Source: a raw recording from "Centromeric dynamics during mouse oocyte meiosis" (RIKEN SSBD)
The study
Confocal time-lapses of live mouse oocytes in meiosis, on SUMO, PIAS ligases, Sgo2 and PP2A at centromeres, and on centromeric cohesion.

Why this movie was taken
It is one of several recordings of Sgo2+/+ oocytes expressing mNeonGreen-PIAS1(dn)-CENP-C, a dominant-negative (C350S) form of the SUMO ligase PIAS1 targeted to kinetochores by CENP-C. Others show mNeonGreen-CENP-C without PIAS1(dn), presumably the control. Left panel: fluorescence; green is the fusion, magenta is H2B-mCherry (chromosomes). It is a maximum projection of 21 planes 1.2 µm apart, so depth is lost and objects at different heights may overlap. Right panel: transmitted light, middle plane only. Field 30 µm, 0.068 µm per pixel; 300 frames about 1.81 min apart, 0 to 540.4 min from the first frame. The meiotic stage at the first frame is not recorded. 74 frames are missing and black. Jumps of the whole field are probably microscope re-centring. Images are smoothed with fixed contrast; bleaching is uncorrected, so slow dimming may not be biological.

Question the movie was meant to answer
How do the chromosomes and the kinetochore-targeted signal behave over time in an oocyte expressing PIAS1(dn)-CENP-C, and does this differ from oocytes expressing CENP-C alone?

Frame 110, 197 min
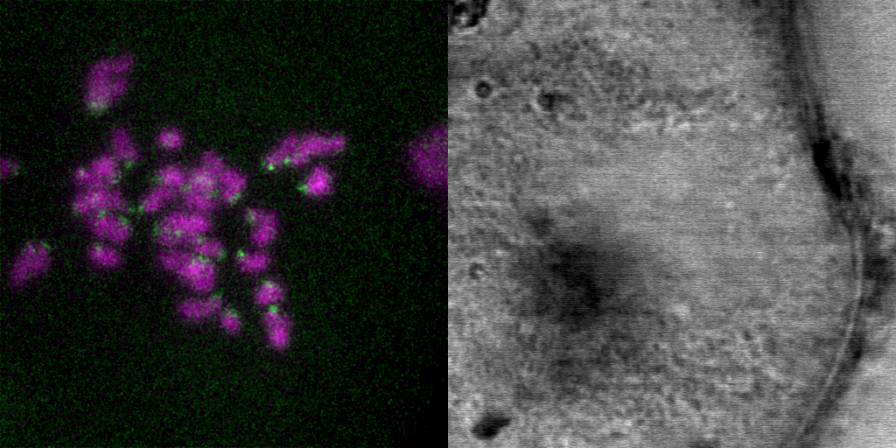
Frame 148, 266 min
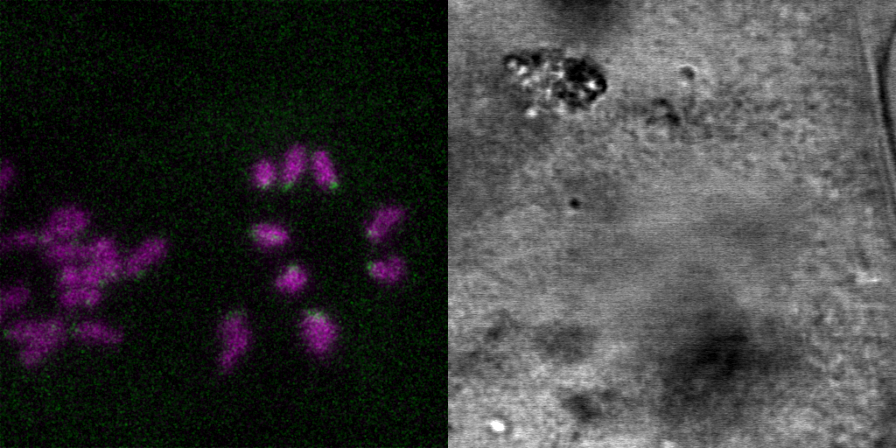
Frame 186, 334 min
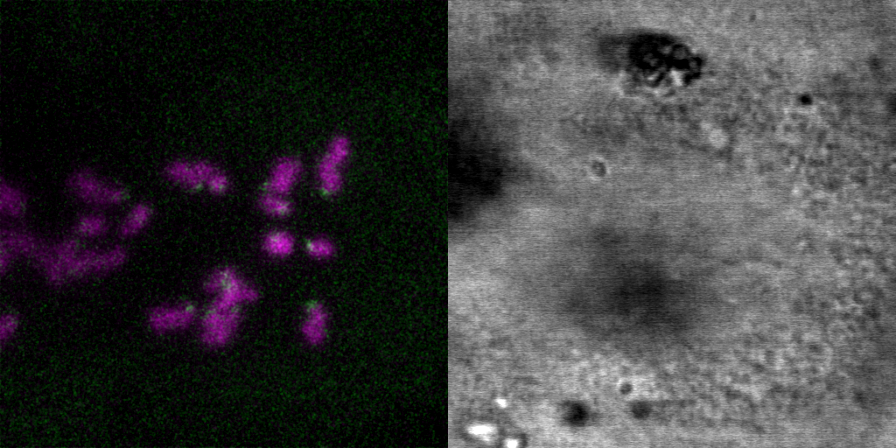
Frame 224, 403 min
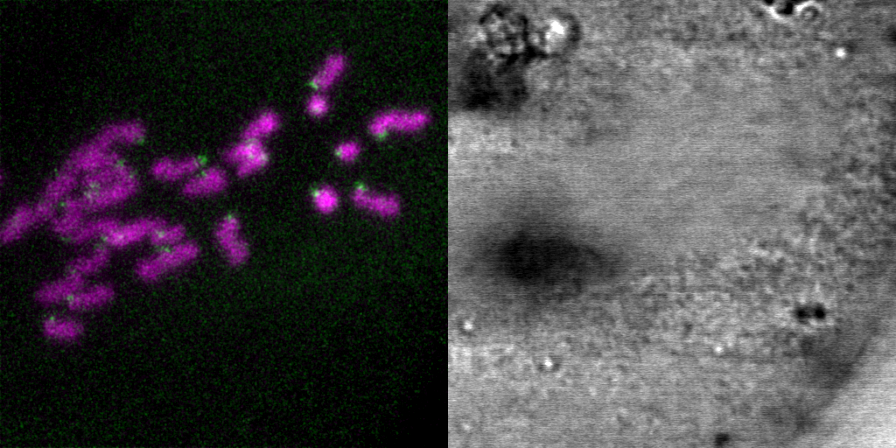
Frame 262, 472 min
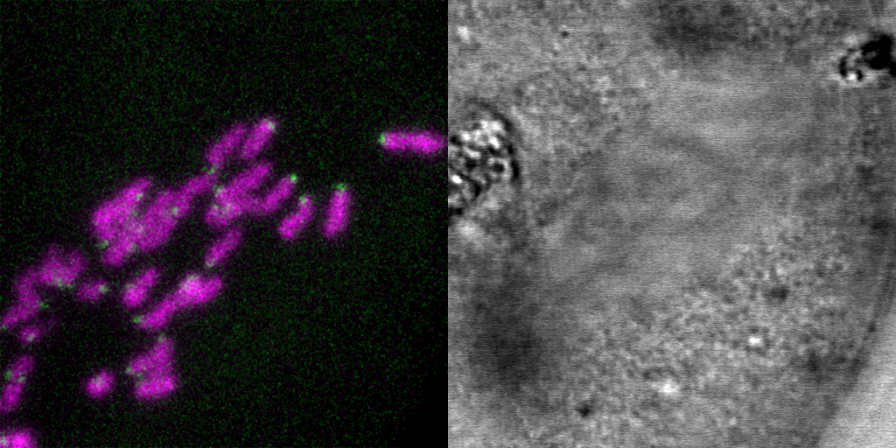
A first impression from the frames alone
Orderly homologue separation is followed by more than five hours without a stable metaphase II plate. In frames 19-25 the homologues part with kinetochores leading, and no chromosome is left in the gap. After frame 110 the retained bodies scatter, form bands and form rosettes, but no sampled time shows a narrow plate. The notes report that two CENP-C-only oocytes had regathered by about 195 min after anaphase I. A defect limited to meiosis II is known for loss of centromeric protection (Sgo2-deficient oocytes). Inference: blocking PIAS activity at kinetochores may weaken sister cohesion or its protection. Faulty attachment of intact pairs, or fusion overexpression, remain possible.

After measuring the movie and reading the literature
No full plate after orderly first division
In three of three dividing mouse eggs whose centromeres carry a blocked SUMO-attaching enzyme, the chromosomes did not all gather in the second division in the frames examined, probably because sister chromatids had come apart too early, which was not tested directly here.

The decisive tests of cause, spreads and Rec8 or Sgo2 staining, cannot be made on these movies, and no wild-type PIAS1-CENP-C movie is offered. What follows separates the seen behaviour from its inferred cause.

Seen: this oocyte divides its homologues in good order. Anaphase I begins at frame 20; two sets part with kinetochores leading and no visible laggard in f21-25. I checked this order closely in this movie only; L1 at f41 shows faint material between its sets. The retained set recompacts, then scatters by f81-110, and 0 of 34 later frames viewed (146 are non-black) shows a complete plate, up to about 507 min after anaphase I.

The same holds for 3 of 3 PIAS1(dn) oocytes that divided, in the frames viewed. L4 is milder, with a plate and several rods outside it. L1 has many black frames, and in at least one late frame 0.94 of its H2B area lies in one object. The fourth oocyte never divided. Two of two CENP-C controls regathered, though only one shows a narrow plate, and both end about 200 min after anaphase I. At 120-195 min the medians are 6, 4 and 5 separate bodies against 1 and 1. Projection, polar bodies and the field edge affect these counts, but frames 268 and 270, unclipped, still show scatter.

Inferred: sister cohesion was lost after anaphase I, and unpaired chromatids cannot biorient. In f268-270 most separable bodies are rods with one terminal focus, apparently more than 20. One-focus bodies are commoner in the main movie (75%) and L4 (83%) than in controls (45%). But L1 (61%) is hardly above control L8 (56%), body sizes are similar in both groups, and noise added to control green copies the late pairing values. Measurement therefore supports separation in two of three oocytes, weakly; in L1 it is a judgement by eye. Intact dyads with faulty attachment, and a non-catalytic effect of tethered PIAS1, remain possible. The controls come from another day.

The weight comes from print. PMC12436617, which I opened, says that the SUMO pathway and PIAS are required for pericentromeric cohesin maintenance after anaphase I, citing Ding et al. 2018. This movie, labelled Fig. 3C, appears to belong to that evidence; I could not open the paper. Failure of single sisters to align in meiosis II is also known (PMC5612927). The first reader's observation stands, the inference is likely and not tested here, and neither is new.

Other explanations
1. Intact dyads with faulty attachment or congression, sister foci unresolved: about 13%. For: similar body sizes, frequent one-focus calls in controls, some two-focus bodies. Against: rods with one terminal focus, apparently in excess of 20; known effect of the reagent. 2. Non-catalytic effect of tethering PIAS1, or overexpression: about 20% as a contributing cause, compatible with loss of cohesion. Controls carry CENP-C alone, come from another session, cannot be matched for expression, and no wild-type PIAS1-CENP-C movie is offered. 3. Imaging damage: about 4%; controls were imaged at the same interval but for less time after anaphase I. 4. Normal prometaphase II: controls regather by about 125-140 min after anaphase I, PIAS1(dn) oocytes do not; under 2% as a full account. 5. Projection, field edge, re-centring, polar body: these inflate counts and could hide a plate in single frames, but under 3% for the scatter itself, which is visible in unclipped f268 and f270.

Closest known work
Nearest opened: PMC12436617 (opened by keyword), which cites Ding et al. 2018 for the requirement of SUMO and PIAS after anaphase I, and itself reports many single sisters with S1121A separase, a different cause. PMC5612927 (opened by keyword): Mps1 inhibition delocalises Sgo2 and gives single sisters before metaphase II; its Discussion says that single sisters cannot properly align at the metaphase II plate; same outcome, different perturbation. PMC8629431 (opened by keyword): removal of centromeric Rec8 converts bivalents to single chromatids after meiosis I; direct cleavage. PMC8013787 (opened by keyword): control dyads become single chromatids on activation; no SUMO. PMC7617652 (opened by keyword): SGO2 loss in human oocytes; no PIAS. PMC5222697 (abstract only): GEI-17/PIAS in congression in C. elegans oocytes. Ding et al. 2018: not opened. Left as new: nothing established.

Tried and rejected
Second-moment spread as a plate score: confounded by polar body and field edge. H2B maxima as a chromosome count: main and control overlap. Body size as single/dyad test: no difference seen. Nearest-neighbour pairing of foci: SNR-sensitive, over-detects in control L8, and does not separate L1 from noised control or late main from noised control; kept only as weak support. L7 as a replicate: no anaphase I.

